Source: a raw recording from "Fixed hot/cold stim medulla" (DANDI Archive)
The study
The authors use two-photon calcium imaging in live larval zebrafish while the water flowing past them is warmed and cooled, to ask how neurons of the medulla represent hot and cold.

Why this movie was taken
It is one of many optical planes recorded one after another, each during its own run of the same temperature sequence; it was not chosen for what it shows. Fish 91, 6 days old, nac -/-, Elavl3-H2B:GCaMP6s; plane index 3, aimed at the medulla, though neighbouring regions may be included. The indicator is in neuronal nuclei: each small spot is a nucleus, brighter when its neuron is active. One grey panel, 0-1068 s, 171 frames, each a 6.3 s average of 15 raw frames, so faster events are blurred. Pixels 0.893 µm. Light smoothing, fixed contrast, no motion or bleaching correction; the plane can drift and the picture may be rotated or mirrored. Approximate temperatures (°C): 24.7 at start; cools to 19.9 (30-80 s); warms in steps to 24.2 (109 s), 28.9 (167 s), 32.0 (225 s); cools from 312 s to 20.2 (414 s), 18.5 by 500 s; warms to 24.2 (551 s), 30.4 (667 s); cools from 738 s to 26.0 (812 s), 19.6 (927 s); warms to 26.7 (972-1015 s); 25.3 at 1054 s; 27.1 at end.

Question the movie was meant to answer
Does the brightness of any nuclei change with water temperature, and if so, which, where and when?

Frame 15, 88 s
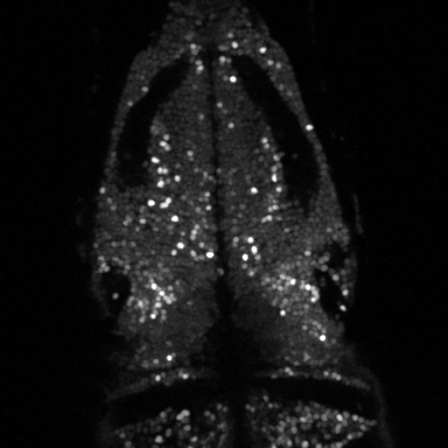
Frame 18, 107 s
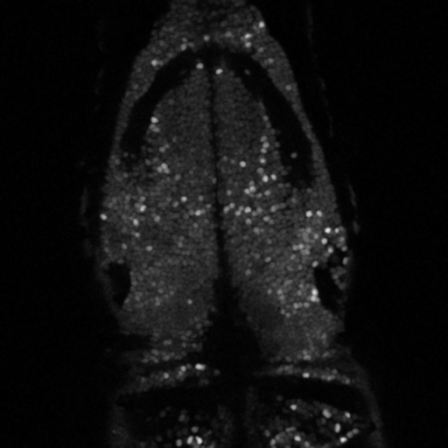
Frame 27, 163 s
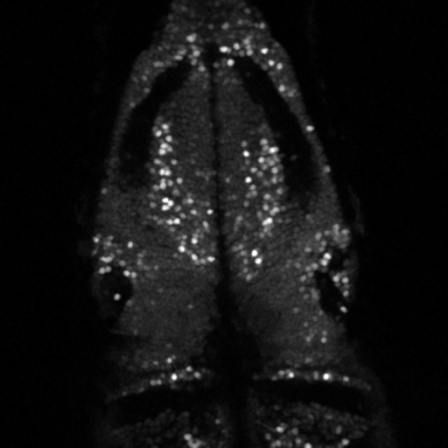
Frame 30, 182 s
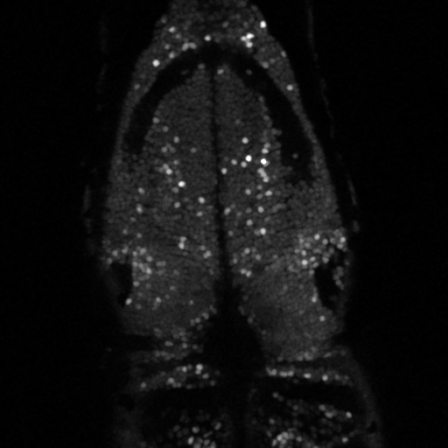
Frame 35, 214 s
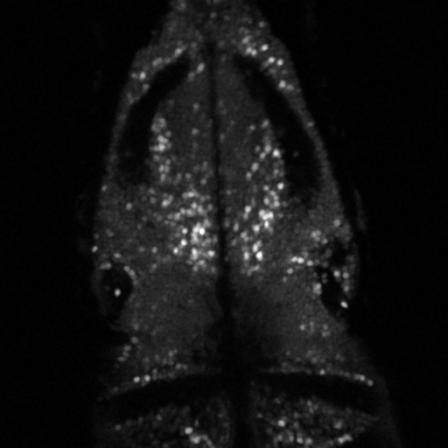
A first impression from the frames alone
Some paramedian positions are bright at both hot and cold extremes and dark between. Seen: the trio's positions are bright at 88 s and 427 s in cold and at 239 s in heat, with at least two of them bright at 666-729 s in the second heating, but dark at 0 s and 823 s near 25 °C. A nearby pair toward the neuropil is bright at 239, 408-427 and 666-697 s. Inference: these cells could report deviation from a preferred range, aversion or arousal rather than temperature. Caution: a neuron on the opposite midline edge is bright at the same depth at 0, 88, 163, 239, 333, 427 and 697 s, so brightness at both extremes can also mark tonically active cells. The dark trio at 0 s is the key control and rests on few frames.

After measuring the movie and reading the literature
Few hindbrain neurons brighten in heat and cold
In one larval zebrafish, one hindbrain neuron (less cleanly a neighbour) was bright whenever it was in view in cold and in hot water and dim in most frames between, but it also lit up on one of four visits near 25 °C, and no such group of cells was found in three other recordings.

Three tests that this claim needs cannot be run: tail movement was not supplied, there is no volume, and the temperature sequence is fixed. One that could be run came out against pure temperature-deviation coding.

The first reader saw a compact trio beside the midline, bright in cold and heat and dark near 25 °C. The plane swings through several layers, so I masked the trio, matched the dim nuclei around it and compared only frames of the same layer. The same three-nucleus constellation recurs within a pixel or two, and its members are visible but dim in neutral frames. The key control is therefore real.

One nucleus carries the result. The top cell is bright in 21 of 21 cold and 26 of 26 hot frames and in 1 of 9 frames at 22.8-26 °C; by visit, in 3 of 3 cold and 4 of 4 hot. Its right neighbour is less clean (18/21, 26/26, 3/9), and the left one is weak in the first heat step. The lateral pair is not U-shaped: one nucleus is already lit at neutral, and those beside it are tonic or heat-only.

Several measurements go against a simple U-shape. During fast rewarming from 19 °C the top cell was bright at 25.9 and 26.8 °C, though dim at the same temperature in slow cooling. It was bright at 12 s before the bath had changed, and looser depth matching raises the neutral count to 5 of 24. Others go against my preferred reading of a change, arousal or motor signal: cold activity comes without strong blur, heat activity outlasts the ramps, and distance from 25 °C predicts the top cell better than rate or blur and better than any circular shift. The cause remains untested.

There is no evidence for a class of such cells. In this plane 15 of 159 nuclei pass for both extremes against 12.4 expected by chance; two other planes of this fish give 3 of 282 and 1 of 201, and another fish 0 of 165. The adjacent plane shows bright nuclei at the same positions in heat but cannot test cold or neutral.

Averaging could mix layers in the blurred frames, but the sharp, steady ones give the same answer. The record holds no results and ten searches found no source paper. Neurons answering heat and cold are known in rat spinal cord and mouse cortex; only the site is new.

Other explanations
1. Distance from a preferred temperature. For: 3/3 cold and 4/4 hot visits, circular-shift test, regression, activity at steady extremes. Against: f162-163 bright near 26 °C, f3 bright at 24.7 °C. About 25%.
2. Different nuclei at different depths. For: large drift, and depth itself covaries with temperature (r=-0.79 for one component). Against: matched geometry and surroundings, dim nuclei visible in neutral frames. About 15% for T, more for L.
3. Chance overlap of hot and cold responsiveness: 15 of 159 nuclei against 12.4 expected (p=0.20). This does not make T unreal but leaves no evidence for a class; compatible with the main reading and rival 1.
4. Tonic cells read as U-shaped: true for much of the pair and the opposite-edge cell, not T.
5. Thermal effect on the indicator: unlikely, since neighbours are hot-only, cold-only or unchanged. Under 5%.
6. Projection, averaging or excerpting: one plane, no projection. Averaging 15 raw frames can mix layers when the plane moves (blurred f26, f34-36, f104, f160), so those are weak evidence, but sharp steady frames (f39, f69, f113) show the same result. Saturation only understates peaks; brightness recurs, so bleaching cannot explain it.

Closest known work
PMC8687733 (opened as passages), the nearest: in anaesthetised rats most spinal wide-dynamic-range neurons fire to both noxious hot and cold, with a response curve rising at both ends. Same: heat and cold converge on single neurons. Differs: rat spinal cord, noxious skin contact.
PMC9946826 (opened as passages): mouse posterior insular cortex has broadly tuned neurons responding to cooling and warming, about as common as tuned ones. Same: calcium imaging of both responses in one cell. Differs: cortex, brief skin steps.
Left as new: only the site, one or two nuclei in the hindbrain of a larval fish during slow bath changes. Recalled but not opened: work on heat coding across the larval zebrafish brain, fly projection neurons and mouse spinal cord.

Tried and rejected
Whole-field depth index: correlated with temperature, replaced by local masked matching. Six-movie depth search timed out; rerun stopped before fish 71; fish 71 was then matched and counted. First count of 23 'both' of 240 contained duplicates; cleaned to 15 of 159. Plane-2 movie as depth reference failed for cold and neutral. Blur is a weak stand-in for movement.

